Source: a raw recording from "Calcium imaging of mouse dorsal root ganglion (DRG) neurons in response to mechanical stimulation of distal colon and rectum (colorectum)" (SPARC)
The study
The authors image sensory neurons in ganglia still connected to the colorectum ex vivo, to characterize the chemosensitivity of colorectal afferents to acidic hypertonic solution and inflammatory soup and map their locations across thoracolumbar and lumbosacral DRGs. Mechanical stimuli (distension, mucosal shear) came first.

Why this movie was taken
It is one of many recordings, not chosen for what it shows, and may be uneventful. It is the L1 DRG of mouse 20200630 (female, 25.9 weeks, saline group). VGLUT2 neurons express GCaMP6f (brighter when calcium rises); widefield. The stimulus, read from the file name, is probably graded colorectal distension (steps from 15 to 60 mmHg); onset times are not recorded. Only a small share of a ganglion's neurons serve the colon. Top: fluorescence as deposited, reduced in size. Bottom: same field, aligned, each spot's rise over baseline relative to its surroundings (black none, white 4%), lightly smoothed; it hides field-wide changes, and focus shifts, movement or debris can light it up. Rings or crescents there during shifts are probably dust. 175 frames, listed as 0 to 34.8 s, one kept in 12, so brief events can be missed. Scale unknown; the record's pixel size and frame rate do not fit this file.

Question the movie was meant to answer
Do any cells in this ganglion change their calcium signal during the recording, and if so where and when?

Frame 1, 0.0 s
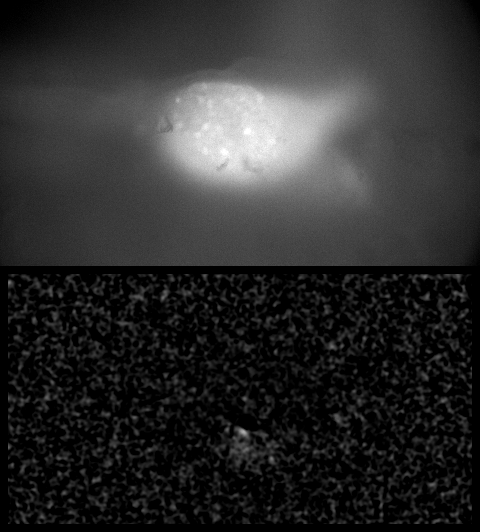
The L1 dorsal root ganglion houses the cell bodies of sensory neurons whose peripheral axons reach skin, muscle and viscera, including the colorectum, and whose central axons enter the spinal cord. When distension stretches the gut wall, mechanosensitive endings of colonic afferents depolarize and fire. Spikes that invade the soma open voltage-gated calcium channels, and GCaMP6f brightens as calcium enters, then fades over roughly a second as calcium is cleared. The probable graded distension would test which VGLUT2 neurons here serve the colon and at what pressure they are recruited; a few scattered responders, or none, would be normal.

The ganglion now appears to be near rest. Its oval body glows diffusely, with pale tracts that are probably nerve or root leaving at its ends, and a few dozen somata stand out. The brightest may express more sensor, lie nearer the surface or hold more resting calcium; one frame cannot separate these. No soma shows a convincing, isolated calcium rise. The strongest relative signal is an irregular patch at the ganglion's lower margin, beside dark debris and over blurred tissue, so a slight movement or focus shift explains it better than firing. A smaller spot nearby is too weak to call.

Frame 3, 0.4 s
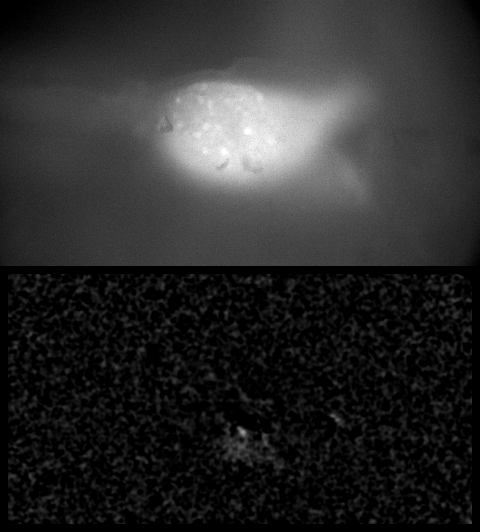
The sensory neurons stay near rest: no soma in the L1 ganglion gains a distinct calcium rise over these 0.4 s, and the bright somata keep the same relative brightness. If the colon is already being distended, it has not visibly recruited a neuron at this depth, although single spikes may raise somatic calcium too little to detect in widefield.

The patch at the lower margin persists at similar strength. That alone does not exclude firing, because GCaMP6f can stay bright this long after a burst. But the patch remains diffuse and irregular rather than soma-shaped, lies against the debris and borders a darkened band, while the somata hold still. A strand of debris lying slightly out of its average place over the glow fits better than calcium entry. A faint streak in the notch between the two pale tracts also follows an edge, so it too is more likely displacement than a cell. The small spot noted earlier beside the patch has not persisted, which favours noise.

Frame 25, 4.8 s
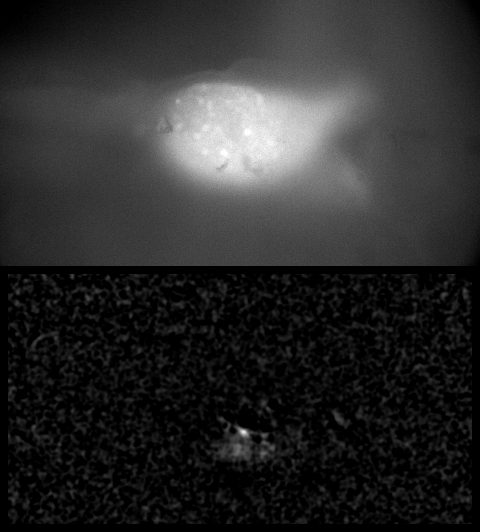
The ganglion makes its first clear movement at the end of this interval, while no resolved soma gains calcium. The somata hold still through 4.4 s; by 4.8 s they have shifted together toward the lower margin, by roughly a seventh of a soma's width. Slow drift would not be this abrupt. Because the ganglion is still tethered to the gut, a tug through the nerve as the colon starts to distend would fit, but after a single step a perfusion or handling change would look the same.

The lower-margin patch follows a different course: it dims near 1.8 s, returns by 2.6 s and is strongest at 4.8 s, although the somata beside it stay put until the jump. A tonically firing neuron beneath the debris could hold calcium up this way. But the core tapers into thin strands around dark gaps, borders the same darkened band and sits above a haze far larger than a soma. A loose strand of debris swinging over the tissue, covering and uncovering its glow, explains this better than either firing or a shift of the ganglion.

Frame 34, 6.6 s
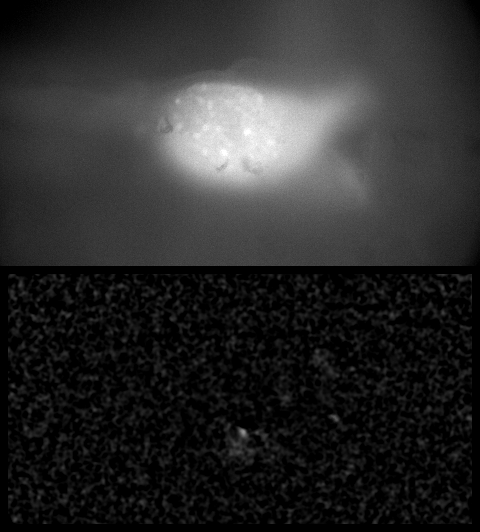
One sensory neuron in the L1 ganglion probably fires here, the first convincing candidate response. A compact, round, soma-sized spot, absent at 5.2 s, appears at 5.4 s in the blurred tissue between the resolved somata and the paired tracts, about 0.6 s after the ganglion jumped. It is strongest from 5.6 to 6.2 s, near 1.5% above its surroundings, is still up at 6.4 s and has mostly faded by 6.6 s. This rise and roughly one-second lifetime fit a spike burst loading the soma with calcium, followed by clearance. The cell is not resolved in the raw fluorescence, so it probably lies below focus, where overlying glow would dilute its signal.

Movement explains it poorly: the somata hold their displaced position while the spot both rises and falls, and the spot has no dark partner. Another recording of this ganglion gives brief rises at the same site with no loose strand at the lower margin, which supports a real, active cell. Its onset soon after the jump would suit an afferent recruited by distension, but one event cannot exclude ongoing firing. The faint patch emerging along the upper tract is too diffuse to assign to a cell.

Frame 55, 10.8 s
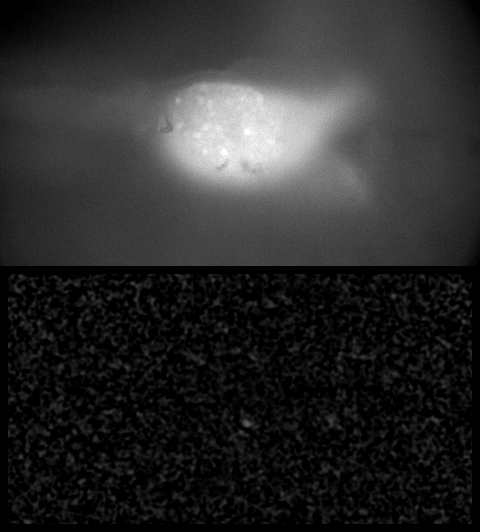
The candidate neuron probably fires again before the ganglion springs back. A faint, compact spot returns near 8.8 s at the same site, between the resolved somata and the paired tracts, and is gone by 9.4 s. The somata are motionless while it comes and goes, so a short burst in a cell below focus, loading calcium and clearing it within about a second, remains the best explanation. This rise is about half the first, perhaps because fewer spikes reached the soma or the peak fell between sampled frames.

The somata then move back toward the upper margin between 9.4 and 9.8 s, recovering about half of the earlier shift. The displacement therefore lasted about 5 s, the step length used in published graded distension of this kind of preparation (PMC6513768), so a pull from the distended colon becomes more plausible. Both rises would then fall within one step, but ongoing firing would also fit. The resolved somata stay quiet. At the lower margin the haze fades by 10.8 s and the core appears on the opposite side of its dark band, as the debris strand swings; a firing soma would not change sides.

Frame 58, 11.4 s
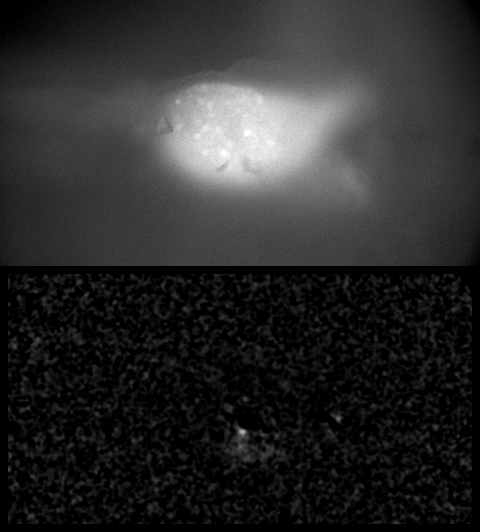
The L1 ganglion is displaced a second time, and none of its neurons gives a convincing calcium response yet. Between 11.0 and 11.2 s the somata jump together toward the lower margin, by about the same distance as at 4.8 s and some 1.4 s after the previous release. A second abrupt displacement of similar size, after a short pause, fits another distension step better than drift or irregular perfusion, although no pressure trace confirms it.

The debris strand at the lower margin swings at about the same time: the patch changes sides by 11.0 s, then its core sharpens while the broad haze returns and a darkened area opens on the opposite side. The streak in the notch strengthens too. Paired gains and losses at separate edges fit displaced material better than a burst in one soma. Two faint spots flank the darkened area at 11.4 s, one at or near a bright resolved soma. That neuron could be starting to load calcium, but shifted edges would leave the same trace, so persistence after the strand settles would be the test. The deep candidate neuron is quiet at this moment.

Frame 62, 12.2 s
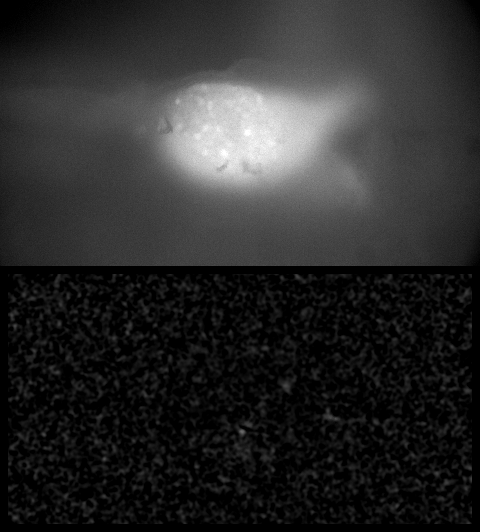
The deep candidate neuron stays quiet, and a weaker spot appears at a different place. It is barely above noise until 11.8 s, then stands out at 12.0 and 12.2 s in the same blurred region, but more than one soma width closer to the upper tract than the site that rose near 5.6 and 8.8 s. It therefore should not be counted as a third burst of that cell. A neighbouring neuron below focus could have loaded calcium briefly; the spot is only just stronger than the largest noise, so this is a weak candidate.

The ganglion itself holds the displaced position reached at 11.2 s, so neither a recoil nor a new tug accounts for the spot. The haze and core at the lower margin fade as it grows because the debris strand is swinging back over tissue that is otherwise still. The two spots beside the darkened area, including the one near a bright soma, fade as that area closes, so displaced edges explain them better than calcium entry.

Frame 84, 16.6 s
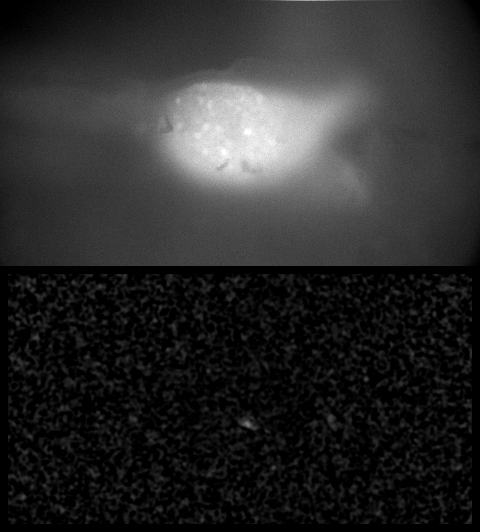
The deep candidate neuron probably fires a longer or repeated burst. The weak neighbouring spot has faded by 13.0 s. From about 13.4 s a new rise builds at the site that was active near 5.6 and 8.8 s, again to within a fraction of a soma; it is elongated at first, then compact, is strongest around 14.4 s and has gone by 15.0 s. The somata hold still from 11.2 to 16.0 s, so a rise and fall within that period is unlikely to be a sliding feature, and its return to the same place strengthens the case for one cell. It starts over two seconds after the ganglion was displaced, a less direct fit to a pressure onset than the first rise.

The ganglion then springs back between 16.0 and 16.2 s, about 5 s after the displacement began. This second hold of the same length makes graded distension, which is often given in timed steps, a better explanation than perfusion. At the lower margin the core changes sides by 13.6 s, fades and strengthens again through 16.6 s while the somata are mostly still, so the loose strand is moving over them. No resolved soma brightens.

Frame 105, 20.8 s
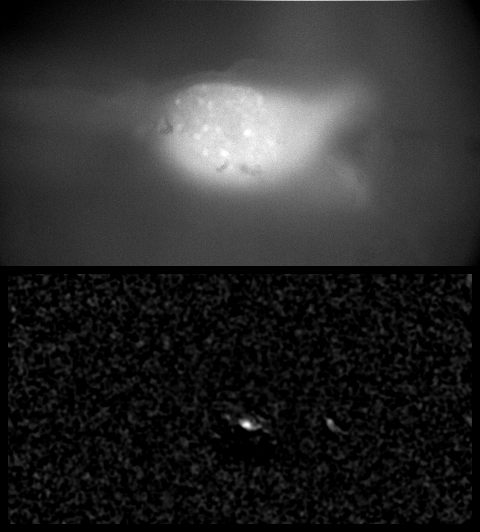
The L1 ganglion is displaced for the third time, and no neuron shows a calcium rise with it. The somata stay at their released position until 17.4 s, jump toward the lower margin by 17.8 s and then hold. The jump is about as large as the two before and comes about 1.5 s after the second release, so the pattern of steps and pauses continues. The candidate neuron gives no recognisable transient after this onset; if the steps are distension, it does not answer every one.

The strongest signal comes from the debris strand. The lower-margin patch nearly vanishes at 17.2 s, before the ganglion moves, recovers by 18.8 s, dips at 19.4 s and is strongest at 20.8 s, with a broad region below it darkening from 20.0 s. A neuron firing repeated bursts could fluctuate like this, and the core is compact enough to resemble a soma. But it lies at the upper edge of the debris, whose outline has sunk lower relative to the somata. Glow being uncovered there would brighten the spot without calcium entry. The streak in the notch strengthens alongside it, perhaps because the same fluid movement shifts an edge there.

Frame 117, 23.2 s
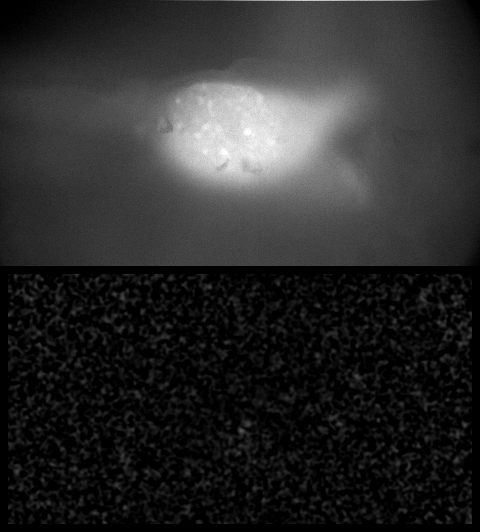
The L1 ganglion is released again, and none of its resolved neurons shows a calcium rise before, during or after. The somata hold their displaced position until 22.4 s and are back by 22.8 s, so this third displacement also lasted about 5 s. Release of tension through the nerve as the colon empties would fit this regular timing better than perfusion, though no pressure record confirms it.

A faint spot appears at the deep candidate's site near 22.6 to 23.0 s, during and just after the release. It could be a weak burst, but it barely exceeds noise and coincides with the recoil, so it should not be counted as secure firing. The lower-margin patch dips at 21.2 s, peaks near 22.0 s, weakens by 22.8 s and is almost gone at 23.2 s, with the notch streak and the darkened region below waxing and waning alongside. Its decline continues for several tenths of a second after the somata have stopped, and the debris strand ends higher against the nearby somata. A calcium decay would not reverse a loss of signal beside it or move debris, so the strand swinging back is the better explanation.

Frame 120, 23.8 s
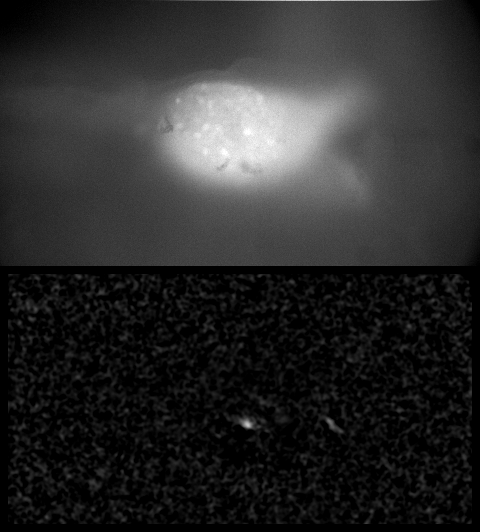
The ganglion rests in its released position here, and no resolved neuron shows a calcium rise. The somata do not move measurably between 22.8 and 23.8 s, so the changes at the lower margin are not another displacement of the tissue. Instead the debris strand swings on its own: a weak spot with haze beneath it persists at 23.4 s, then by 23.6 s the signal has moved to the upper edge of the debris and the tissue below has darkened. The new core is strongest at 23.8 s, when the streak in the notch between the tracts also becomes clear.

A burst in one soma could load GCaMP6f this fast, and the core alone would pass for a cell. But calcium entry would not darken the tissue beside it or brighten a distant edge. Loose material pushed by moving fluid could do both while the anchored somata stay still, so perfusion is a fair guess for this flicker even if the larger, stepwise shifts come from the colon. The deep candidate neuron has returned to baseline.

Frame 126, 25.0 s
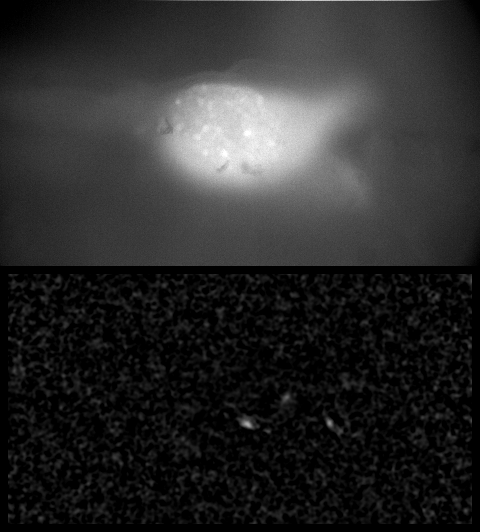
The deep candidate neuron probably fires again, just after the ganglion is displaced for the fourth time. Between 24.0 and 24.2 s the somata jump toward the lower margin, about a third farther than in each earlier jump, after a pause of about 1.5 s. A compact, soma-sized spot with a faint halo then rises at the candidate's site: it is near noise at 24.4 s, clear at 24.6 s, strongest at 24.8 s and slightly weaker at 25.0 s. This onset 0.2 to 0.4 s after the jump fits mechanically evoked spikes loading the soma with calcium, and the halo fits light scattered from a cell below focus.

The somata are already steady while the spot rises, which argues against simple displacement, though a slow tilt of deeper tissue is not excluded. The larger jump would suit a higher distending pressure, but pressure is not recorded. At the lower margin the core and notch streak weaken at 24.2 s and return by 24.6 s as the loose debris swings separately. The resolved somata remain quiet. The rise near 5.6 s also began soon after a jump, yet those near 8.8 and 14.4 s did not, so recruitment by distension is plausible rather than shown.

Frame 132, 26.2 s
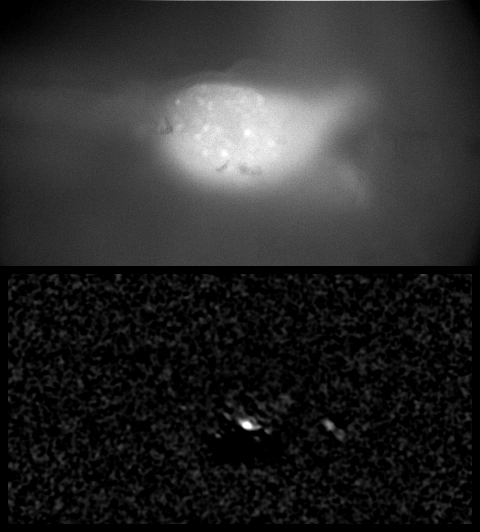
The deep candidate neuron's signal fades and then probably rises a second time while the ganglion holds still. The spot weakens through 25.2 and 25.4 s toward noise, a decay within about a second that fits calcium clearance after a short burst. From 25.8 s a weaker rise returns, centred on the same site and highest near 26.0 s. The somata stay at the position reached at 24.2 s throughout, so a further shift of the ganglion cannot explain it. A second, smaller burst would, although the glow is less compact and strands from the nearby margin are brightening at the same time, so confidence is lower than for 24.8 s.

The debris strand, not the ganglion, is what moves on. From 25.4 s the margin core grows steadily, tissue below it darkens over an area many somata wide and the notch streak lengthens, while the somata beside them do not move. Faint spots and strands around the core by 26.2 s are probably edges of debris. No resolved soma shows a rise of its own. If the held position marks distension, firing early in the step that then declines would suit an adapting mechanoreceptor, but ongoing firing would look alike.

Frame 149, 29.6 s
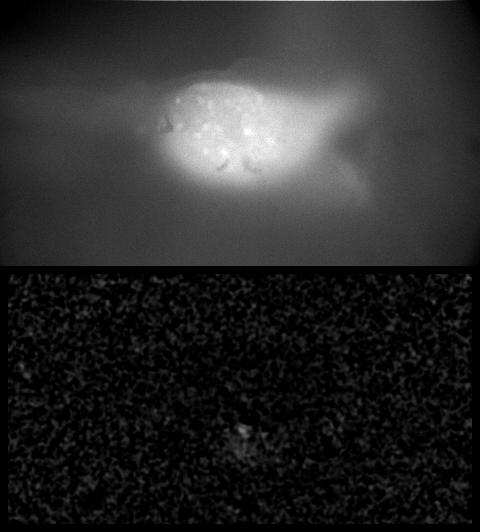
The L1 ganglion keeps its displaced position until 29.0 s and springs back by 29.2 s, and no resolved neuron shows a calcium rise of its own. This fourth hold, begun at 24.2 s, again lasts about 5 s. Four holds of equal length, separated by pauses of about 1.5 s, match the four timed pressure steps used in published graded distension of this kind of preparation (PMC6513768), so the colon pulling on the nerve is now the leading explanation, still inferred rather than recorded.

The debris strand moves separately. The lower-margin core, its fringe of small spots, the darkened tissue below and the notch streak persist through 27.4 s, weaken together at 28.0 s and return by 28.4 s, all while the somata are still. The strand then flips upright by 29.6 s, a few tenths of a second after the recoil, leaving weak haze where the tissue had darkened and a dark area above.

The deep candidate returns to baseline by about 27 s and stays there through the rest of the hold. The small glow remaining nearby sits beside two dark specks, more than a soma width from the candidate site, so it is probably an edge rather than firing.

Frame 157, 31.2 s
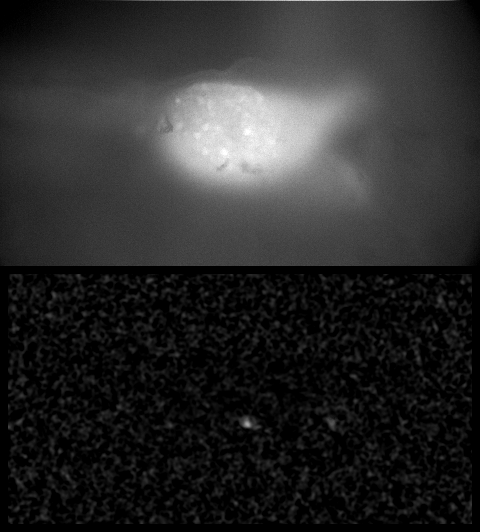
The ganglion is back near its released position and stays there, and no resolved neuron gives a calcium response. The somata only creep the last small part of the way back by 30.2 s, as stretched tissue might relax, so the strong changes at the lower margin are not swings of the ganglion. The debris strand makes them: upright by 29.8 s, it leaves a sharp core with broad haze beneath it and a dark area above, then the pattern weakens through 30.6 s. By 31.0 s the haze is gone, and a compact core sits where the tissue had darkened, brightening by 31.2 s.

That core alone could pass for a firing soma, but it replaces a loss of signal as the strand folds down, and a faint signal reappears at the notch as it grows. With the somata at rest, perfusion or debris shaken loose by the recoil is a likelier cause than a new pull from the colon. A spot at or near a bright soma at 29.8 s has faded by 30.2 s along with the strand's pattern, so an edge effect explains it better than firing. The deep candidate neuron stays quiet after the release.

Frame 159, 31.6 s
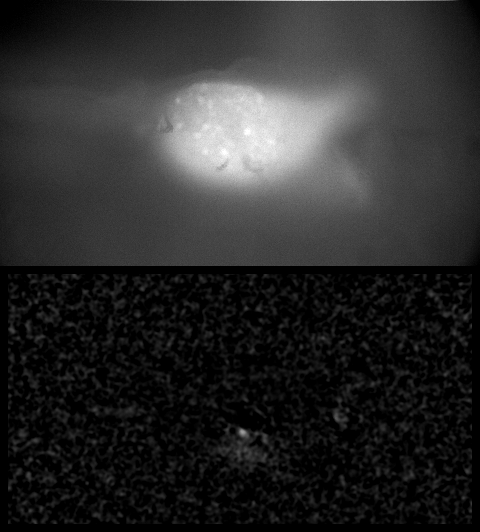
The ganglion stays at rest over these 0.4 s, and none of its neurons gives a calcium response. Only the debris strand moves: the compact core left at the lower margin collapses by 31.4 s, a weaker core replaces it on the other side, and haze spreads beneath. By 31.6 s that core is sharp, the haze spans many somata and the tissue above has darkened, while the nearby debris has thinned and stands upright again.

A burst could brighten a soma this fast, but the old core's signal falls faster than the roughly one-second calcium decay expected here, so neither core is likely to be a neuron. This repeats the arrangement of 29.8 s without any shift of the anchored somata, which points to a flexible strand flipping between two positions in moving fluid. The notch signal becomes a small crescent, more like shifted dust or an edge than a cell. The deep candidate neuron stays quiet.

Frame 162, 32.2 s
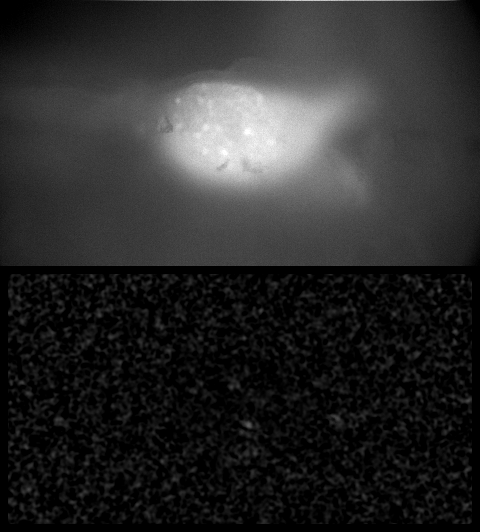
The ganglion remains still, and no neuron shows a convincing calcium rise. The debris strand at the lower margin leaves its upright position for an intermediate one: by 31.8 s the sharp core and the broad haze have both faded to near noise, and the darkened tissue above has filled in. By 32.0 s a small, compact core sits on the opposite side of the former one, then weakens by 32.2 s as a trace of haze reappears.

GCaMP6f in a firing soma should fade more gradually and stay in place. A core that collapses within about 0.2 s together with haze spanning many somata, then reappears offset, fits debris moving over glowing tissue better. The crescent at the notch blurs into a faint patch over the same interval, so the same fluid movement may disturb an edge there. Since the somata do not shift with any of this, it says nothing about pull from the colon. A weak spot among the resolved somata barely exceeds the flicker, and the deep candidate neuron stays quiet.

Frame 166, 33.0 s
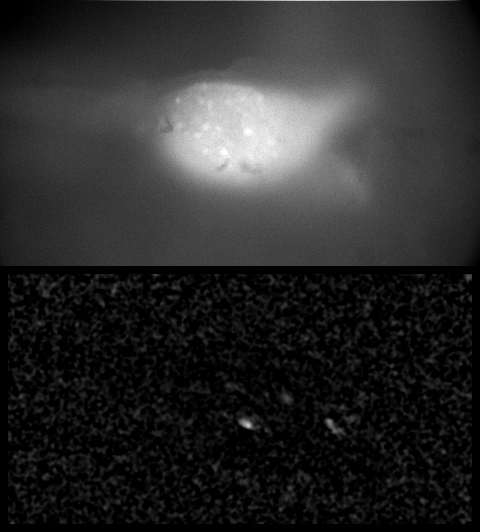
The deep candidate neuron probably fires once more, this time with the ganglion at rest. A faint, soma-sized spot returns at the same site between the resolved somata and the paired tracts, barely above noise at 32.8 s and clearer at 33.0 s. The somata have not moved since they settled near 30 s, so tissue displacement cannot produce it. A short spike burst in a cell below focus fits, though the spot is weak and slightly elongated.

This bears on the cause of the earlier rises. Two of them followed displacement of the ganglion within about 0.6 s, as a distension-sensitive afferent might, but this one comes almost four seconds after the last release. The neuron therefore probably also fires spontaneously, or keeps discharging after the stimulus. The lower-margin core grows by 32.4 s and the notch streak sharpens by 32.6 s, then both hold nearly steady; with the somata still, this is the debris strand and another loose edge settling, not a renewed pull. No resolved soma shows a separate rise.

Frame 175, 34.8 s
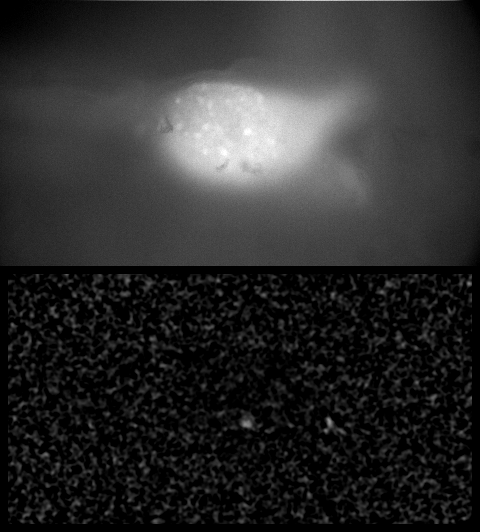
The deep candidate neuron's last calcium rise ends here: its spot is slightly weaker at 33.2 s and gone by 33.6 s, about a second after it emerged. That decay fits calcium clearance after a short spike burst, and the somata stay still throughout, so the ganglion's movement did not remove it. The margin core and notch signal fluctuate to the end as the loose strand stirs; the rounder core at 34.8 s is not secure because noise rises throughout that final frame.

Over the whole recording, no resolved soma responds convincingly. One cell below focus fires intermittently at a single site, best supported near 5.6, 14.4 and 24.8 s and more weakly near 8.8, 26.0 and 33.0 s. The ganglion was displaced four times, from 4.8, 11.2, 17.6 and 24.2 s, each for about 5 s, probably by stepped distension. Five of the six rises fall in those holds, two within 0.6 s of their start, but the third hold gives none and the last rise comes at rest. The same site also fires in another recording of this ganglion, including before its first shift, so ongoing activity is at least as likely as a response to distension.

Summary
The L1 ganglion holds sensory cell bodies, and spikes that invade a VGLUT2 soma admit calcium and brighten GCaMP6f, which fades over roughly a second. Through 34.8 s, the resolved somata kept uneven but steady brightness, with no convincing rise. The whole ganglion moved in steps: it jumped by about a seventh of a soma's width, or slightly more, at 4.8, 11.2, 17.6 and 24.2 s, held each time for about 5 s, and was released near 9.7, 16.2, 22.7 and 29.2 s. This matches timed steps of graded distension used in this kind of preparation (PMC6513768), so the colon probably pulled through the nerve. The brightest signal, at the lower margin, came from a loose strand of debris swinging over the tissue, often while the somata were still. Compare 11.4 s (core with haze beneath it and dark tissue above), 23.2 s (nearly neutral) and 31.2 s (core where tissue had darkened). Between the somata and tracts, one neuron probably below focus rose repeatedly at the same site, near 5.6, 14.4 and 24.8 s and more weakly near 8.8, 26.0 and 33.0 s.

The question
Yes, probably one cell does, though no resolved neuron changes its calcium signal convincingly. The neuron between the resolved somata and the paired tracts rises by about 1 to 1.5% over its surroundings, for about a second each time: clearly at 5.4 to 6.6 s, 13.4 to 14.8 s and 24.6 to 25.4 s, and weakly near 8.8, 26.0 and 33.0 s. It rises and falls while the ganglion is still, and another recording of this ganglion shows activity at the same site. A spot near 12.0 s lies more than a soma width away and is only a weak candidate for a neighbour. None is in the frames repeated above, which mainly show debris at the lower margin. The link to distension is open: two rises began within 0.6 s of a displacement, but the third displacement gave none and the last rise came at rest. Weak or deep responses may be missed.

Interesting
1. The deep neuron may combine ongoing firing with a response to distension. Confidence is moderate that the cell is real and active, low that the colon drives it. In the other recording it fires before the first shift too. Recording at rest, then many repeats of each pressure with a logged trace, would separate the two; two-photon imaging at its depth would resolve the soma.

2. The ganglion's own movement may report the stimulus. Four holds of about 5 s with pauses of about 1.5 s are well measured; that they are distension steps is inferred. Recovery was incomplete after the first, as if the tissue settled, and the last jump was largest, as a higher pressure might produce. Filming the gut and logging pressure would test this, and slackening the nerve should abolish it.

3. Some resolved somata stayed much brighter than their neighbours without transients. This probably reflects sensor level or depth, but higher resting calcium is possible. Confidence is high for the difference, low for its cause. A depth stack, an expression reference and high-potassium challenge would help, the last confirming that the quiet cells can respond.

